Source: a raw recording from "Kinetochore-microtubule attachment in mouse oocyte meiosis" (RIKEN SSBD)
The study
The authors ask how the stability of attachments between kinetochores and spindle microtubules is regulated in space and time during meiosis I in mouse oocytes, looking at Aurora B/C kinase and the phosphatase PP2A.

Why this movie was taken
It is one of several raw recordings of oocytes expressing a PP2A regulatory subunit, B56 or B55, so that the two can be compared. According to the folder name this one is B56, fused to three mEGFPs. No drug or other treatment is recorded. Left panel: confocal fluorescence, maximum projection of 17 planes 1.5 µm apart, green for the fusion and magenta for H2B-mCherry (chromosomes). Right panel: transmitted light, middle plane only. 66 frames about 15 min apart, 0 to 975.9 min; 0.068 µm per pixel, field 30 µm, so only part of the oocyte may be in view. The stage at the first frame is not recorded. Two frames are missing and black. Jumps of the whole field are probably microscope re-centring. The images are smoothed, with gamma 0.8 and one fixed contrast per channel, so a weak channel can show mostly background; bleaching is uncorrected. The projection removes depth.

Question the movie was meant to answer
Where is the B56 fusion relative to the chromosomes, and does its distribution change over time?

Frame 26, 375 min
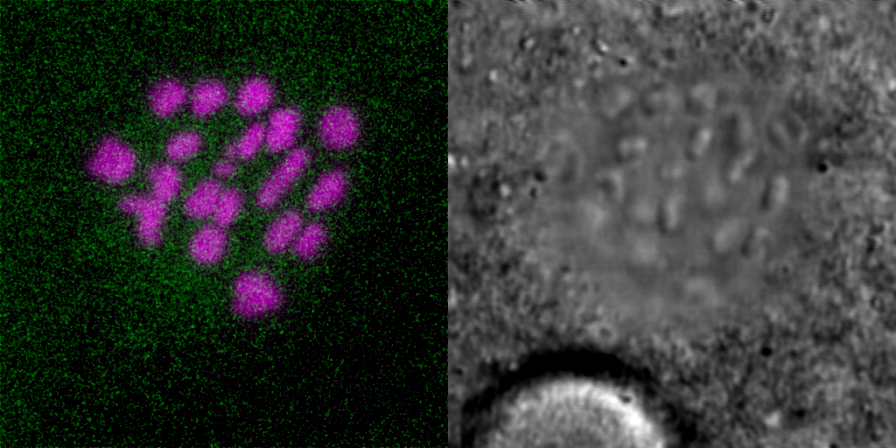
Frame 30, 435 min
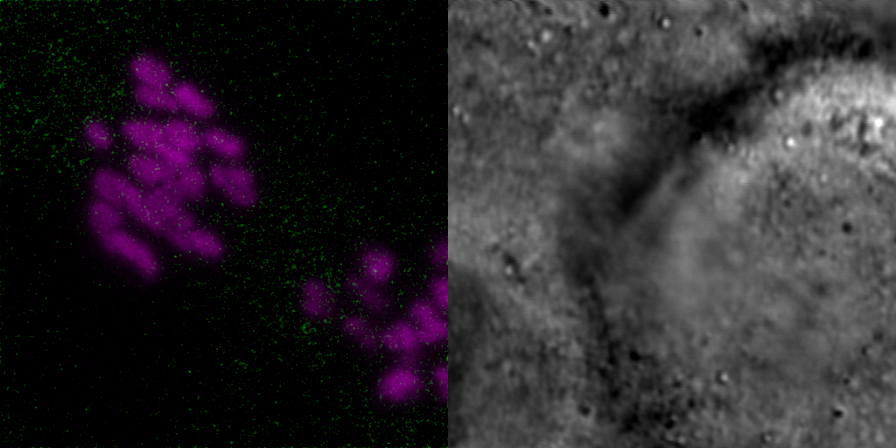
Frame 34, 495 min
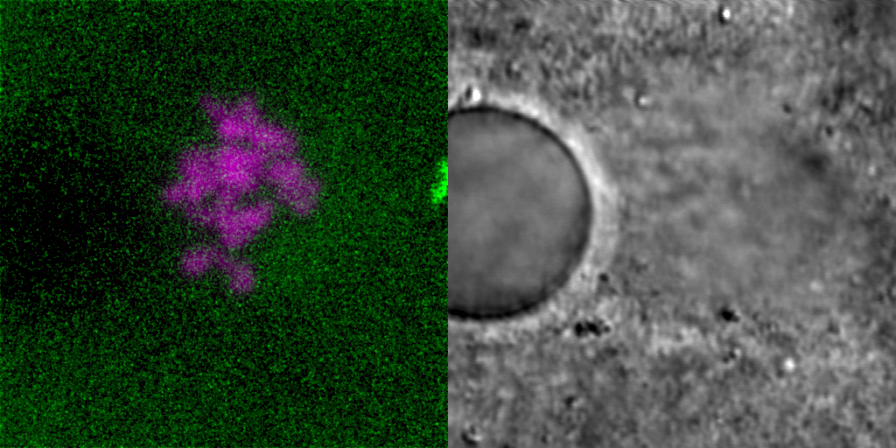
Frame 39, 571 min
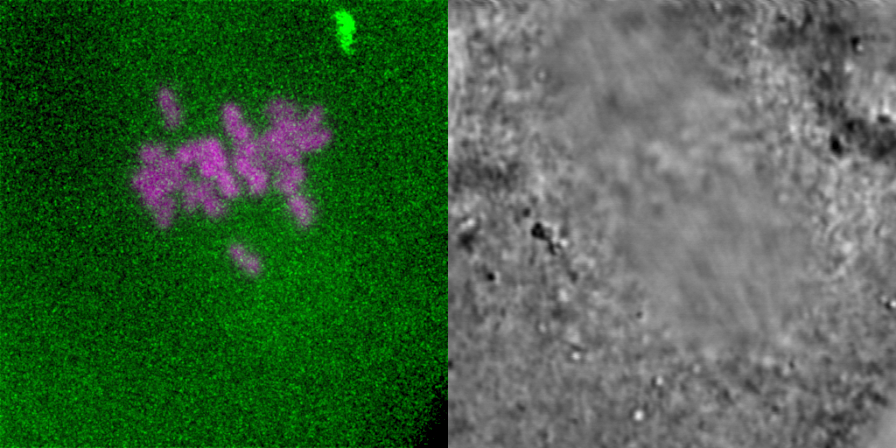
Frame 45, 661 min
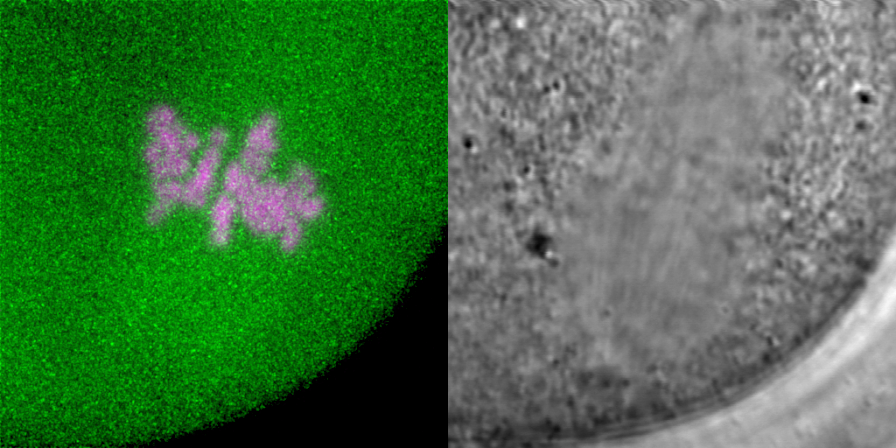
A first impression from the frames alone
B56 patch at the presumed meiotic midbody after anaphase I. Frames: a faint local B56 signal appears at the field edge at 465 min, is bright at 495 min, weaker and grainy at 525 min when H2B-mCherry is also dim, and bright and compact (about 2.5 by 4 µm) at 556-571 min. It stays several µm from the chromosomes and is the only discrete B56 structure in the movie. Inference: it is probably midbody-bound B56, suggesting PP2A-B56 acts in abscission or midbody remodelling in oocytes. The background does not mention this. Autofluorescent debris or protein trapped in a narrow neck could look similar.

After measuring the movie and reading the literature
Tagged B56 collects near egg–polar-body bridge
In three of four mouse egg cells, a tagged form of the phosphatase subunit B56 gathered into one bright body after the first division, where the bridge between egg and polar body is expected, but no marker shows that it is the bridge and nothing here tests what it does.

What is missing comes first. No movie carries a midbody or microtubule marker, mEGFP alone or endogenous B56, so midbody identity is inferred and a role in abscission is untested.

A cell dividing its cytoplasm leaves a bridge whose core, the midbody, derives from the spindle midzone. The first reader saw a B56 patch after anaphase I in one oocyte and proposed midbody binding.

The patch is real: main frames 32-39, about 3.5 x 2.2 µm, up to 15 times local background in display values, with no red counterpart. Those values are clipped and gamma-adjusted. Changes in brightness may reflect focus, and loss after frame 39 may reflect the field edge. At frame 36 the patch is only 0.9 µm from chromosomes. Maximum projection could not make it, but could create apparent overlap with chromosomes.

A compact post-anaphase body occurs in 3 of 4 B56 cells. In L13 it follows a streaky 11 x 3.4 µm plate, 81 degrees to the line to the chromosomes. This resembles a midzone, although only one chromosome set is in view. The plate is in 1 of the 3 positive cells; L19 and main show both sets at anaphase without it. In L19 a crescent is followed to frame 49 and lies on the oocyte/polar-body boundary around frames 36-43, though often touching chromosomes in projection. L5, weak and apparently abnormal, shows no patch. Neither of 2 B55 cells does, but their bridges were not certainly imaged, so selectivity is open. L13 also has a pole-side arc and a small spot before anaphase, so B56 makes other structures.

Midbody accumulation explains timing, place and shape best, at about 80%; trapped overexpressed fusion is the main rival. The published order for MKLP1 in mouse oocytes, midzone then midbody and persistence between egg and polar body, is similar.

The record and abstract do not report it. The paper, apparently Yoshida et al. 2015, was not found openly, so Figure S3A's caption is unread. The nearest opened paper shows B'gamma1 with PP2A A and C subunits at the HeLa midbody and links B56 to Cyk4 and furrow progression; PP2A-B56 with KIF4A at the mitotic central spindle is also known. Nine searches found no report of B56 at the oocyte midbody (including). What remains new is the case: a B56 fusion at the presumed midbody in mouse oocyte meiosis I.

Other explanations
1. Overexpressed fusion trapped or aggregated in the neck (about 12%). For: overexpression, clipped brightness, no plate in 2 of 3 cells. Against: the L13 plate and no patch in 2 B55 cells. B55 is a weak control: n is 2, contrast differs between movies, and the bridge may be outside the volume. mEGFP alone is not available.

2. Another cellular B56 structure, such as a pole-side arc or a body beside polar-body chromosomes (about 5%). For: the L13 arc and L19 contact with chromosomes. Against: the arc is fainter (display peak 30-93 against up to 254), is before anaphase, and the L19 crescent lies on the boundary.

3. Autofluorescent debris (about 3%). For: dark material in transmitted light at the main patch. Against: no red in main and recurrence at one stage in 3 of 4 cells. Red is slightly raised in L13 (5-6 against 3-4 at f31-33 and f37) and at L19 f33 (7 against 2); this could be bleed-through from clipped green or nearby chromosomes.

4. Display or projection artefact (below 1%). A maximum projection cannot create a compact bright body recurring over consecutive frames. It can create the apparent overlap with chromosomes and hide depth, and clipping can alter shape and size.

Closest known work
PMC5586252 (opened), nearest: in HeLa cells PP2A C, the A subunit and B'gamma1 (a B56) are at the midbody dark zone and bulge, like Cyk4/RACGAP1; B56 binds Plk1-phosphorylated Cyk4; B56 knockdown leaves cells with little furrow ingression. Same: B56 at a midbody. Differs: mitotic human cells. Left as new: a live B56 fusion at the presumed midbody of mouse oocyte meiosis I.

PMC10654508 (opened): mouse oocyte midbody. MKLP1 is at the midzone in anaphase I, then the midbody ring and a transient cap, and stays between egg and polar body after the MII spindle forms. Same: place and order. Differs: MKLP1, not B56; the search words PP2A and phosphatase gave no passage on PP2A.

Bastos 2014 (PMC4274259 as listed; not opened): PP2A-B56/KIF4A at the mitotic central spindle, known here only through checks.

PMC7072534 (opened): mouse oocyte PP2A-B56 review; midbody, midzone and central spindle gave no passage.

PMC12357305 (opened): review; KIF4A may redirect B56 to the anaphase central spindle.

PMC7108865 (opened): B56-KIF4A binding.

PMC6778137 (opened): says PP2A had been implicated in cytokinesis.

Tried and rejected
Debris: no red in main and recurrence in L13 and L19 make it unlikely. Single-cell accident: recurs. Triple-tag property: no patch in B55 L16 and L20, but coverage is uncertain, so not excluded. Detector hits that are not patches: L5 f37-38 (z 9.6-10.3, bright cytoplasmic rim or edge), B55 L16 f32 (z 10.0, on chromosomes), B55 L20 f38 and f51 (z 9.4, 9.1; 0.1 and 0.3 µm2 specks), L19 f1-2 (edge). Kinetics from intensity: rejected, because focus, clipping and the field edge intervene. Binding partner (KIF4A, Cyk4) and ring-or-cap substructure: not testable here.

